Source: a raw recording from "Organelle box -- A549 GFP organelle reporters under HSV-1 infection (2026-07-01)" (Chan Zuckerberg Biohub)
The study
Live A549 human lung adenocarcinoma cells, each well carrying one GFP-tagged organelle marker, were left uninfected or given mCherry-tagged herpes simplex virus 1 (HSV-1) at MOI 3 and imaged on a spinning-disk confocal.

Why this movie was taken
It is one of 16 fields from infected well B6 with GFP-tagged CLTA, a marker for clathrin-coated vesicles; 9 fields from well A6 are the uninfected control. The collection lets organelle markers be followed with and without virus; this field was not chosen for what it shows. Four panels show the same field: top left, CLTA-GFP (maximum projection, perhaps not spanning the cells' whole depth); top right, label-free phase, one plane; bottom left, viral mCherry, which fills infected cells, one plane; bottom right, Hoechst (DNA), one plane. There are 7 frames, at 0, 3, 6, 9, 12, 15 and 18 h after virus was added; 0.351 µm per pixel. Cells can move, divide or detach unseen between frames. Fluorescence has gamma 0.7 and fixed contrast, and the brightest parts can saturate. Bleaching, drift and focus are uncorrected. Fields of one well may overlap and are not independent replicates.

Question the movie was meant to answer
Do the CLTA-GFP pattern, cell shape, viral mCherry signal and DNA stain change over 18 h after virus is added, and if so, when and in which cells?

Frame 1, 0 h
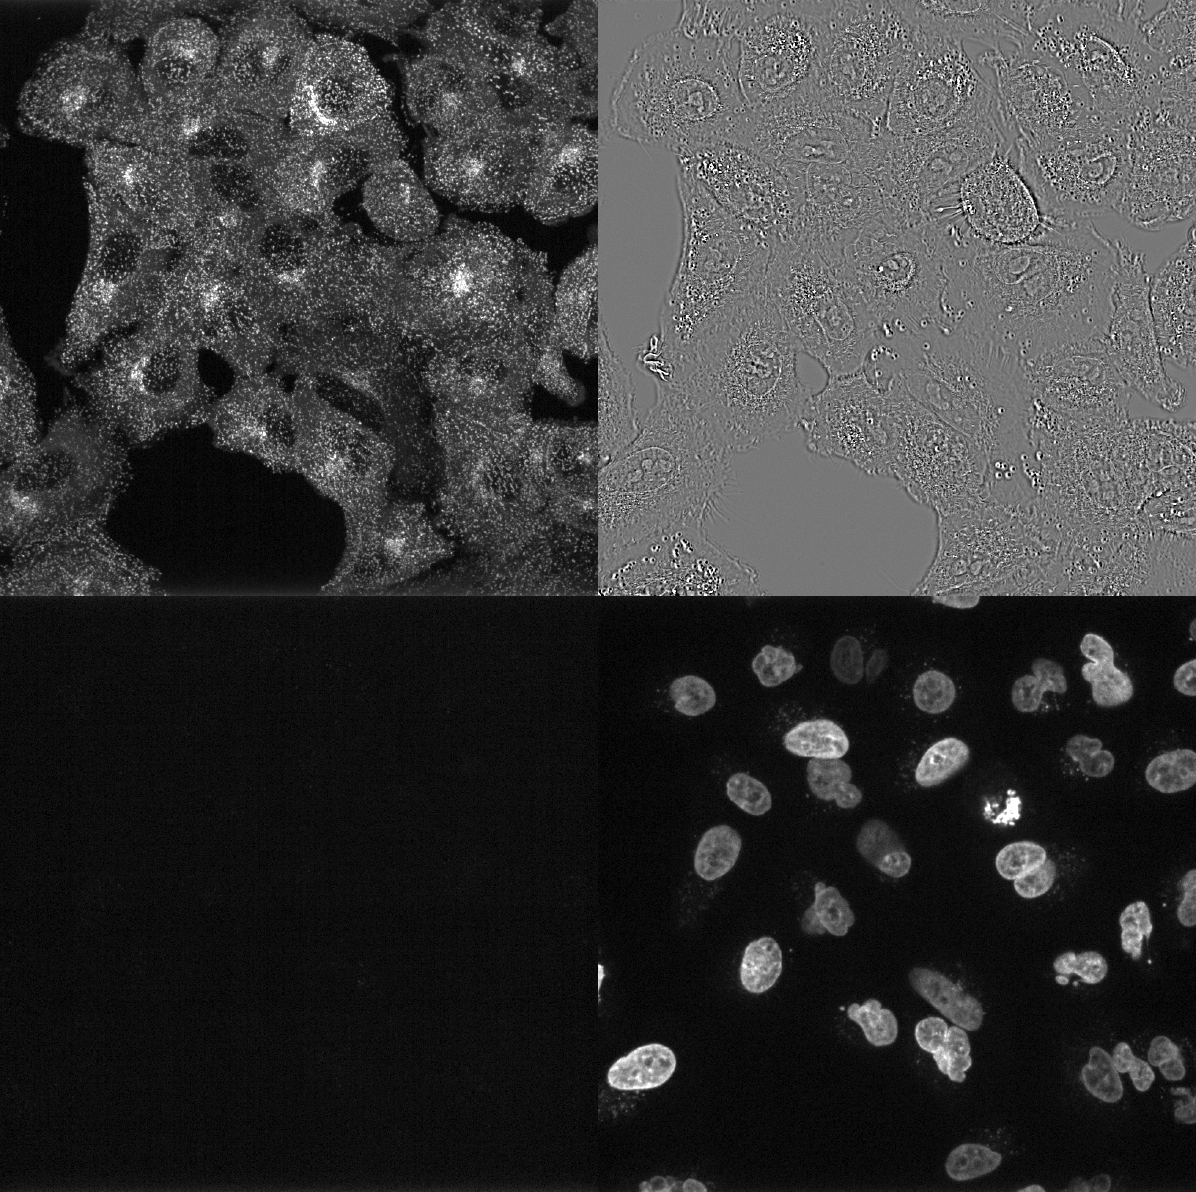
These A549 epithelial cells are running ordinary clathrin traffic, and the virus has yet to show itself. CLTA is a light chain of the clathrin coat, which bends membrane into vesicles at two main sites: the plasma membrane, for endocytosis, and the trans-Golgi network and endosomes, for sorting. Both pools are probably visible here, as scattered puncta across each spread cell and a dense cluster beside many nuclei, over a diffuse haze likely to be unassembled clathrin.

From other work, HSV-1 enters by fusion at the surface or after endocytosis, replicates its DNA in the nucleus, and acquires its final envelope from trans-Golgi or endosomal membranes. The experiment therefore asks whether infection rearranges a coat that works on membranes the virus also uses.

At 0 h no cell makes detectable viral mCherry, as expected before viral gene expression, so this frame serves as the field's own baseline. The cells are flat, joined in sheets with open gaps, and have clear nucleoli. Many nuclei are lobed or apparently paired, an irregularity that precedes any viral effect. One rounded cell holds intensely stained, clumped DNA and trails retraction fibres; it is probably in mitosis, perhaps an abnormal one, though early apoptosis is possible.

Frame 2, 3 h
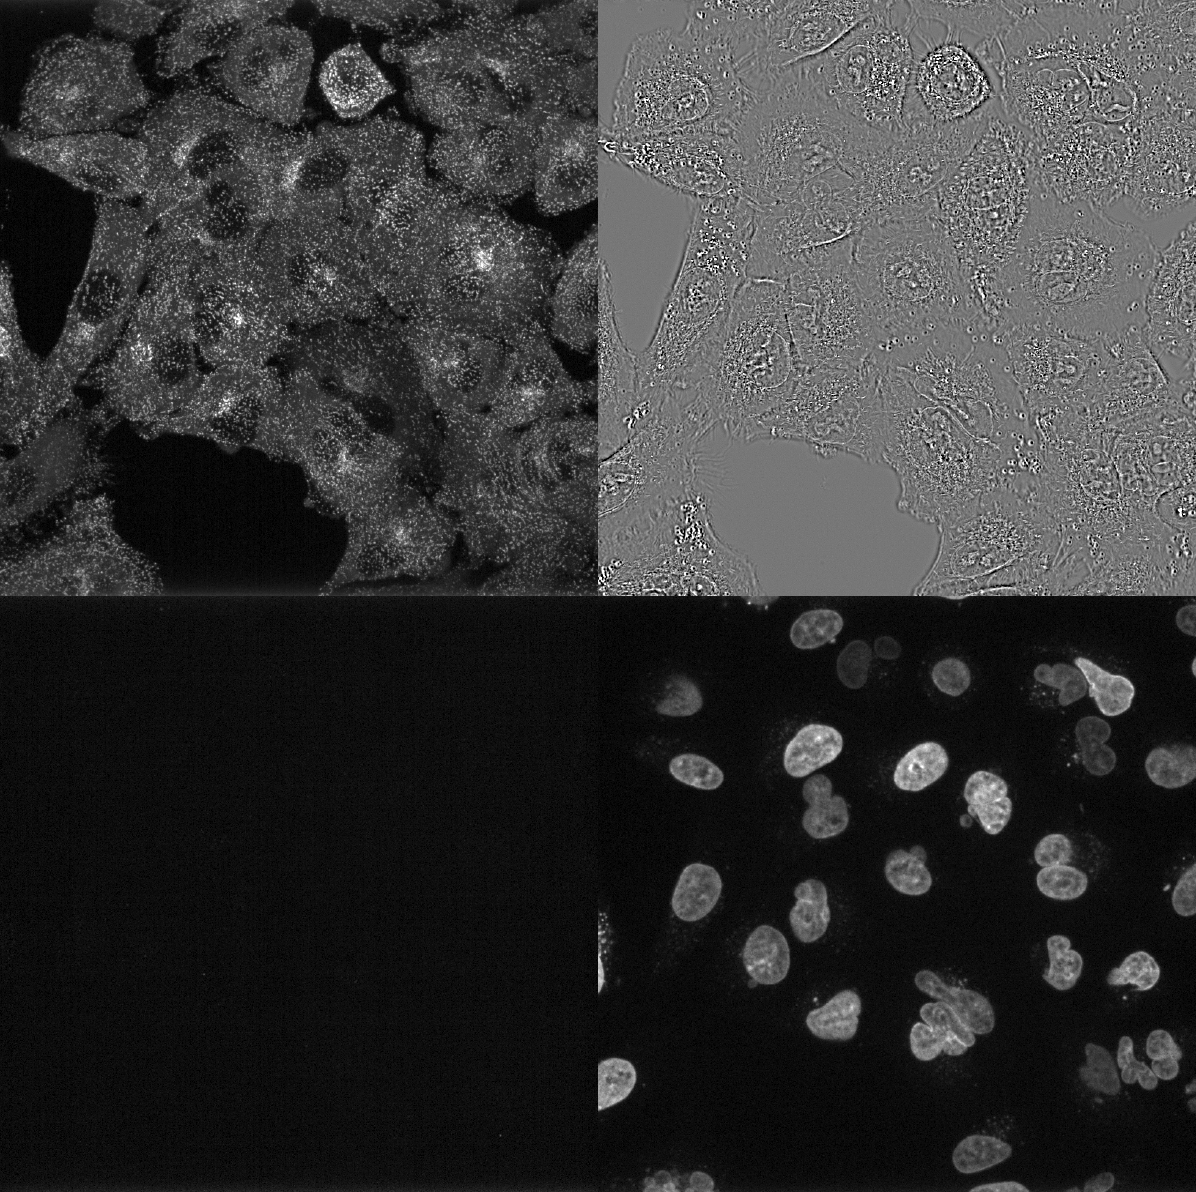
The virus remains invisible: no cell has detectable mCherry at 3 h. That does not mean the cells are uninfected, because HSV-1 typically expresses immediate-early and early genes by now, and the reporter needs time to accumulate and mature. The clathrin system is largely holding its baseline, with scattered CLTA puncta and juxtanuclear clusters persisting in most cells, though some clusters look weaker.

The cell with clumped DNA was probably in mitosis, and early apoptosis now looks unlikely. Where it stood, a spread cell holds decondensed DNA in one cleft nucleus with a small micronucleus beside it. It probably left mitosis without separating its chromosomes properly, which could also explain the lobed nuclei seen at baseline, although the exit fell between frames.

One CLTA-rich cell has rounded up and lost its dense crescent, concentrating coat signal around a smooth, uncondensed nucleus. Early infection, approaching mitosis or loosened adhesion could each explain this. Neighbours have crawled and reshaped, as motile A549 cells do.

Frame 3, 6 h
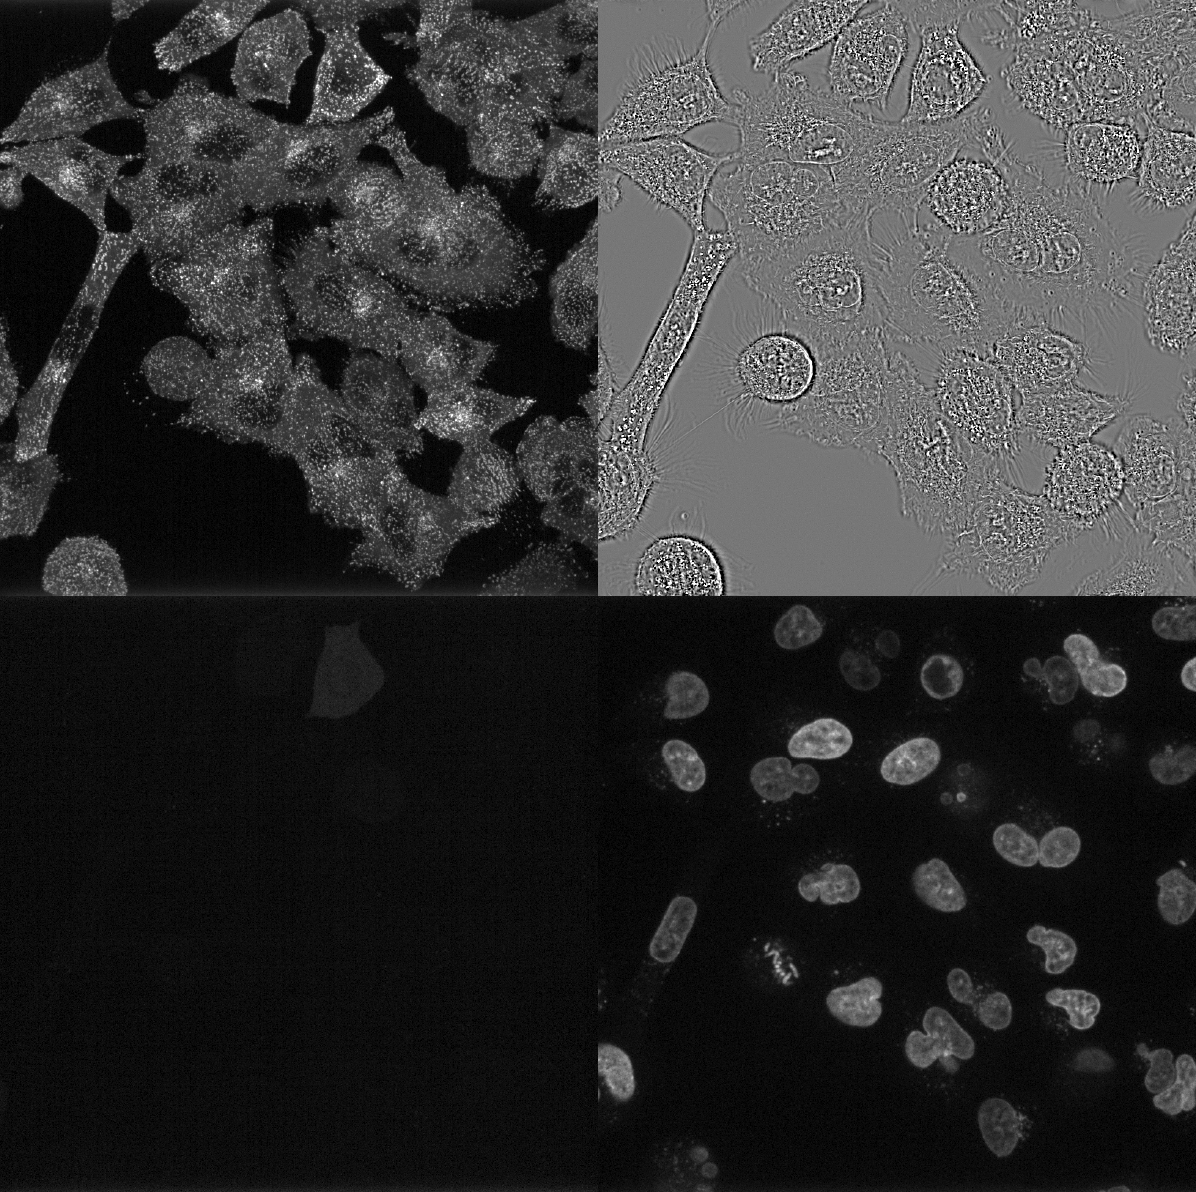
The virus has become visible first in the CLTA-rich cell that was rounded at 3 h. This cell now makes faint mCherry, and its DNA has been pushed into a rim around a large Hoechst-poor interior, a pattern known from HSV-1 replication compartments that displace host chromatin. Early infection therefore now best explains its earlier rounding, although it has since respread into a tapered shape. Its CLTA is strongest along the cell margins, with no obvious juxtanuclear cluster. Two other cells are just above mCherry background: its neighbour and a rounded cell that is probably the one that left mitosis with a cleft nucleus.

Much of the sheet has retracted: cells have narrowed or rounded, gaps have opened, retraction fibres mark former attachments, and cell cover has fallen from about 83% to 66% of the field. Uninfected fields became more covered over the same 3 h, so early infection below detection is likelier than a stress shared by both wells, though each condition is a single well. The retracting cells still hold CLTA puncta, and many keep juxtanuclear clusters.

One rounded cell has condensed chromosomes in a plate, so it is in mitosis; its mCherry is at most a trace above background.

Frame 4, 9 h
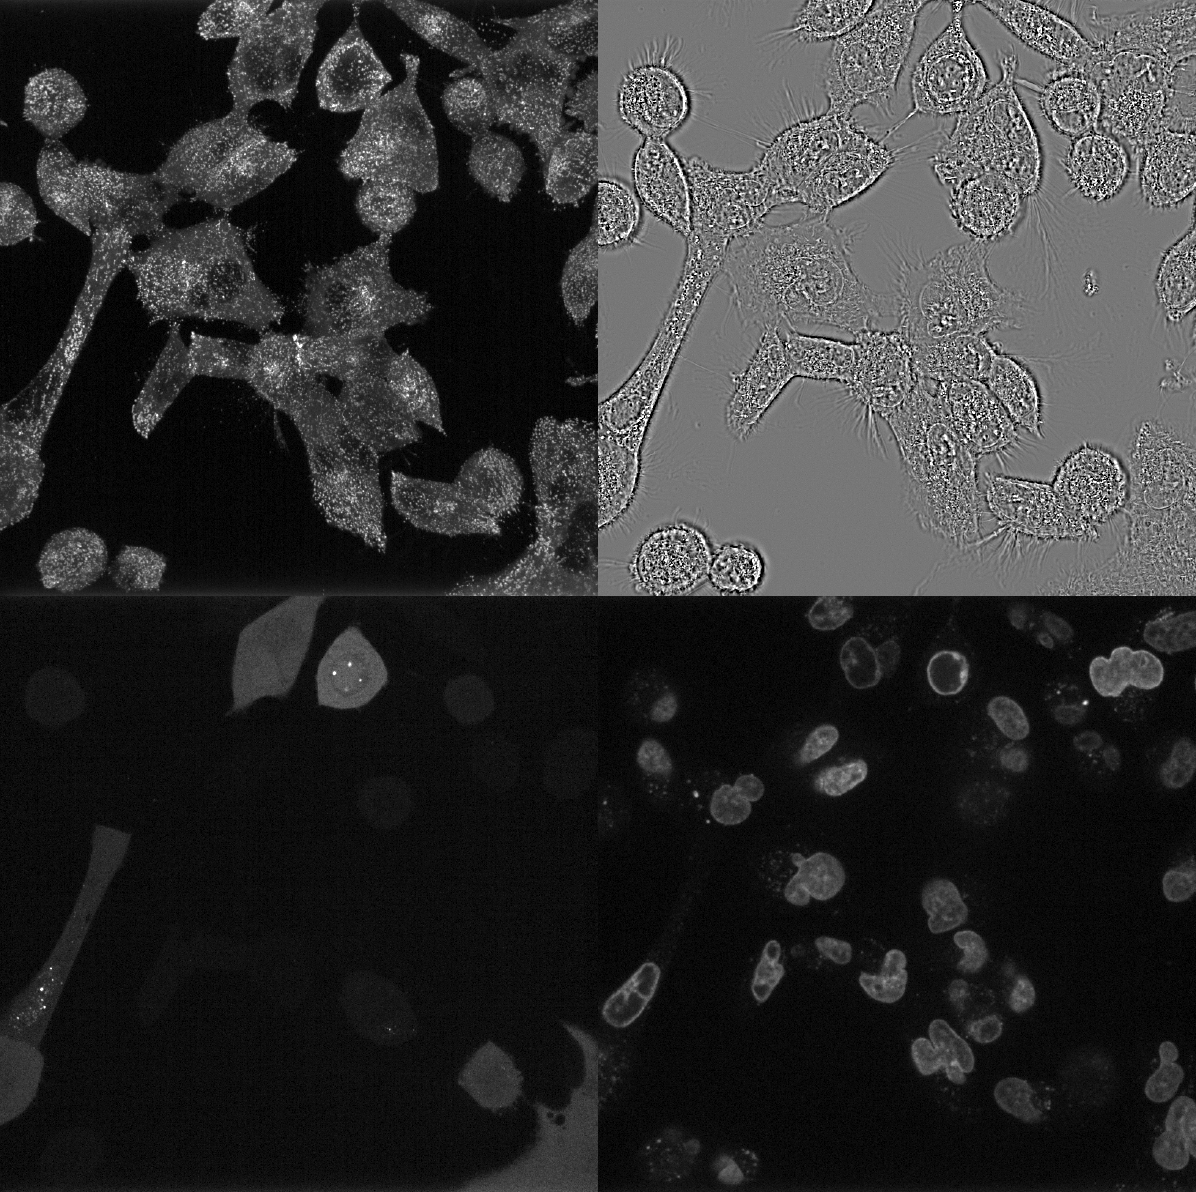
Viral gene expression is now under way in more of the field, but unevenly: about six cells make clear mCherry and several others are faint. One of the faint cells was already rounded and barely detectable at 6 h, so rounding can precede clear reporter signal. This strengthens early infection as one cause of the retraction.

In the first positive cell, chromatin is now a thinner rim around a larger Hoechst-poor space, consistent with growing replication compartments. The long spindly cell has turned positive, and its formerly even DNA now forms a rim crossed by a strand, suggesting compartments that have not merged. The first cell's bright neighbour and two cells with only faint mCherry also have Hoechst-poor nuclear spaces, so this change need not wait for strong reporter. The first and spindly cells have mCherry foci at or over the nucleus, perhaps viral protein assemblies or reporter aggregates.

The sheet has broken into small groups and rounded cells. CLTA puncta persist even in positive cells, so coats have not disassembled wholesale. A flat, mCherry-negative central cell still has dense clathrin beside its nucleus. Where the mitotic cell stood, two narrow, joined cells with faint mCherry are probably its daughters, and one already has a partly hollow nucleus. If so, that infected cell finished dividing.

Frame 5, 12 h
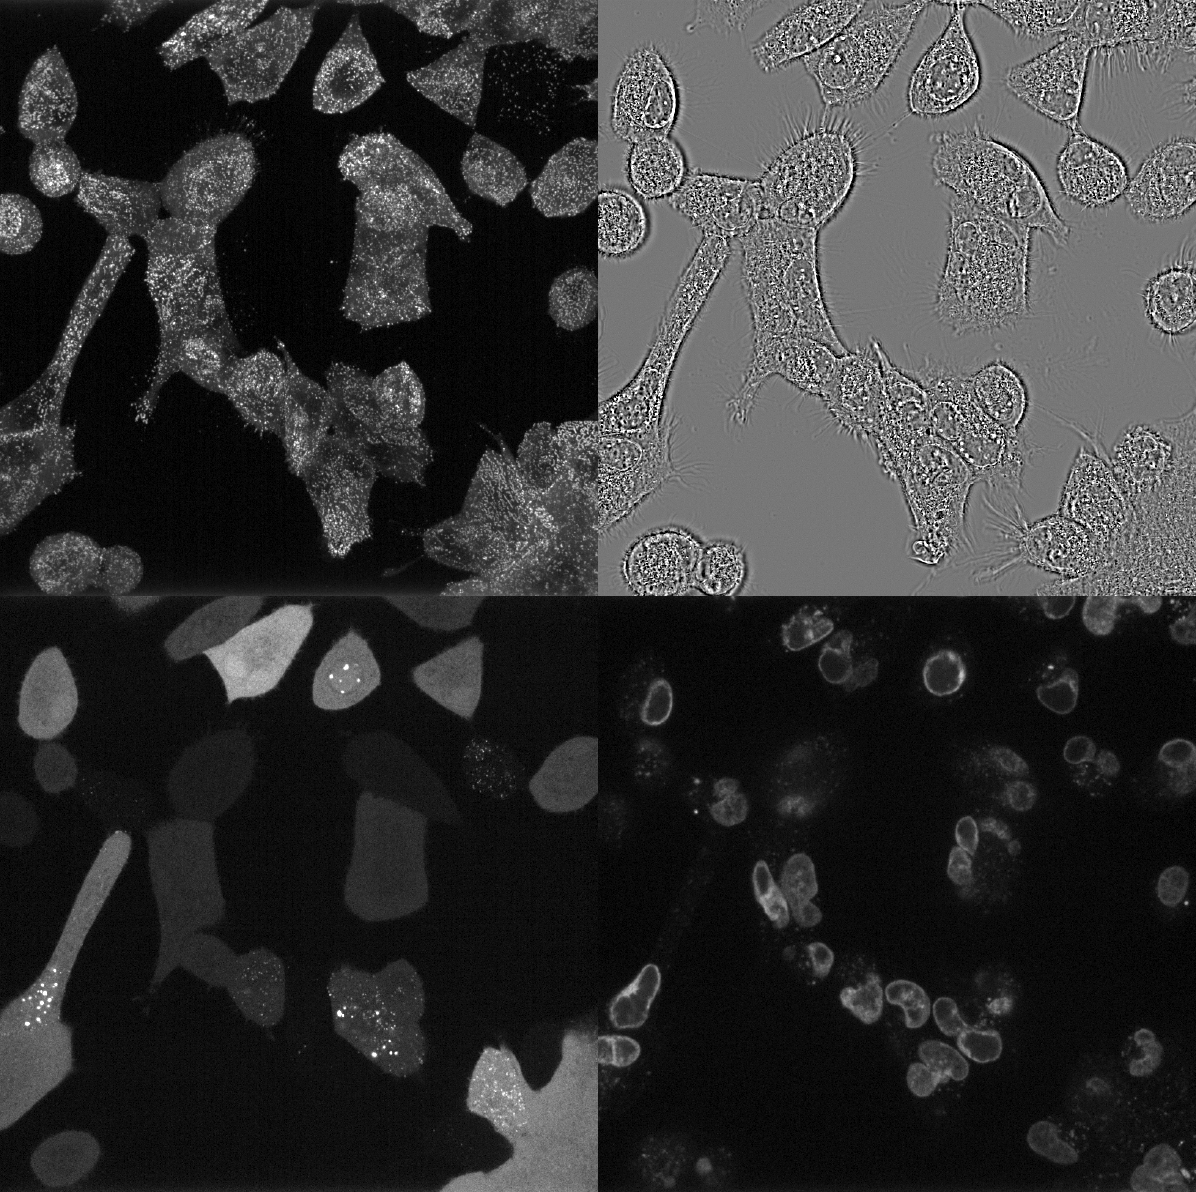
Infection has gone from patchy to nearly field-wide: most cells now make mCherry, though levels differ greatly and one of the paired round cells remains dark. At MOI 3 most cells should receive virus early, so late starters probably reflect uneven dose or slower gene expression; elsewhere, onset varied by more than 3 h even at MOI 5 (PMC5671993). The first positive cell has brightened by about half since 9 h, but its neighbour has risen nearly fourfold and now outshines it, so an early start does not set the rate of reporter build-up.

Hoechst-poor nuclei with chromatin rims have spread to many cells, as expected if replication compartments are expanding. The spindly cell's nucleus has lost its crossing strand, consistent with compartments merging. Its mCherry foci have grown, and several other cells now hold many puncta, perhaps viral assemblies or endosomal material.

CLTA is now mainly scattered, distinct puncta, with few dense juxtanuclear clusters, whereas uninfected cells still have many at this time. This could reflect dispersal of Golgi and endosomal membranes, known in late HSV-1 infection (PMC7948757), or rounding. Near the upper edge, CLTA puncta remain where a cell has retracted, probably coats on membrane left attached to the substrate.

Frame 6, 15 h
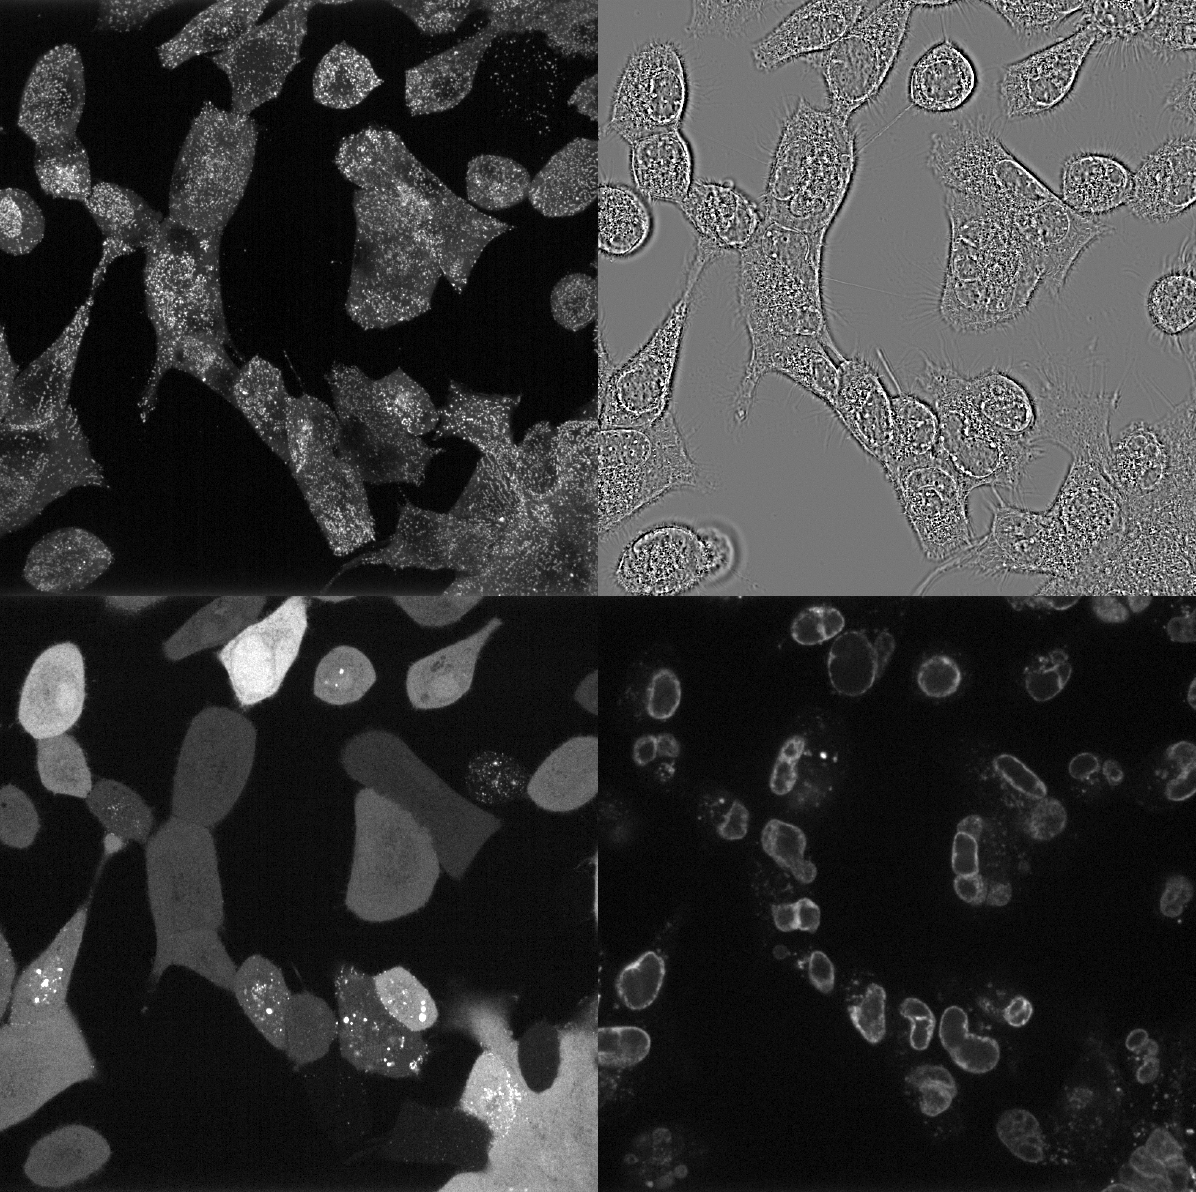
Infection is moving into a late stage, with viral protein still accumulating, but the cells are not simply shrinking away. mCherry rises in most positive cells, and a rounded cell that was dim at 12 h is now about five times brighter, with large foci, so late starters can catch up within 3 h. The first positive cell has gained only about a tenth in mean signal while its outline shrank, so its reporter has probably reached a plateau. Several brighter cells now show mCherry concentrated over the nucleus, probably reporter in the enlarged nuclear space.

Chromatin rims are sharper, and even the lobes of irregular nuclei have separate hollow interiors, suggesting that replication compartments fill each lobe.

The spindly cell's process has thinned to a thread with a terminal bulb, while cells near the lower right have spread into open space, so adhesion is being remodelled in both directions. CLTA remains mostly in scattered puncta despite this respreading, which makes rounding alone a weaker explanation for the lost clusters. The mCherry-dark paired cell now blebs and has lost visible CLTA, so it is probably dying.

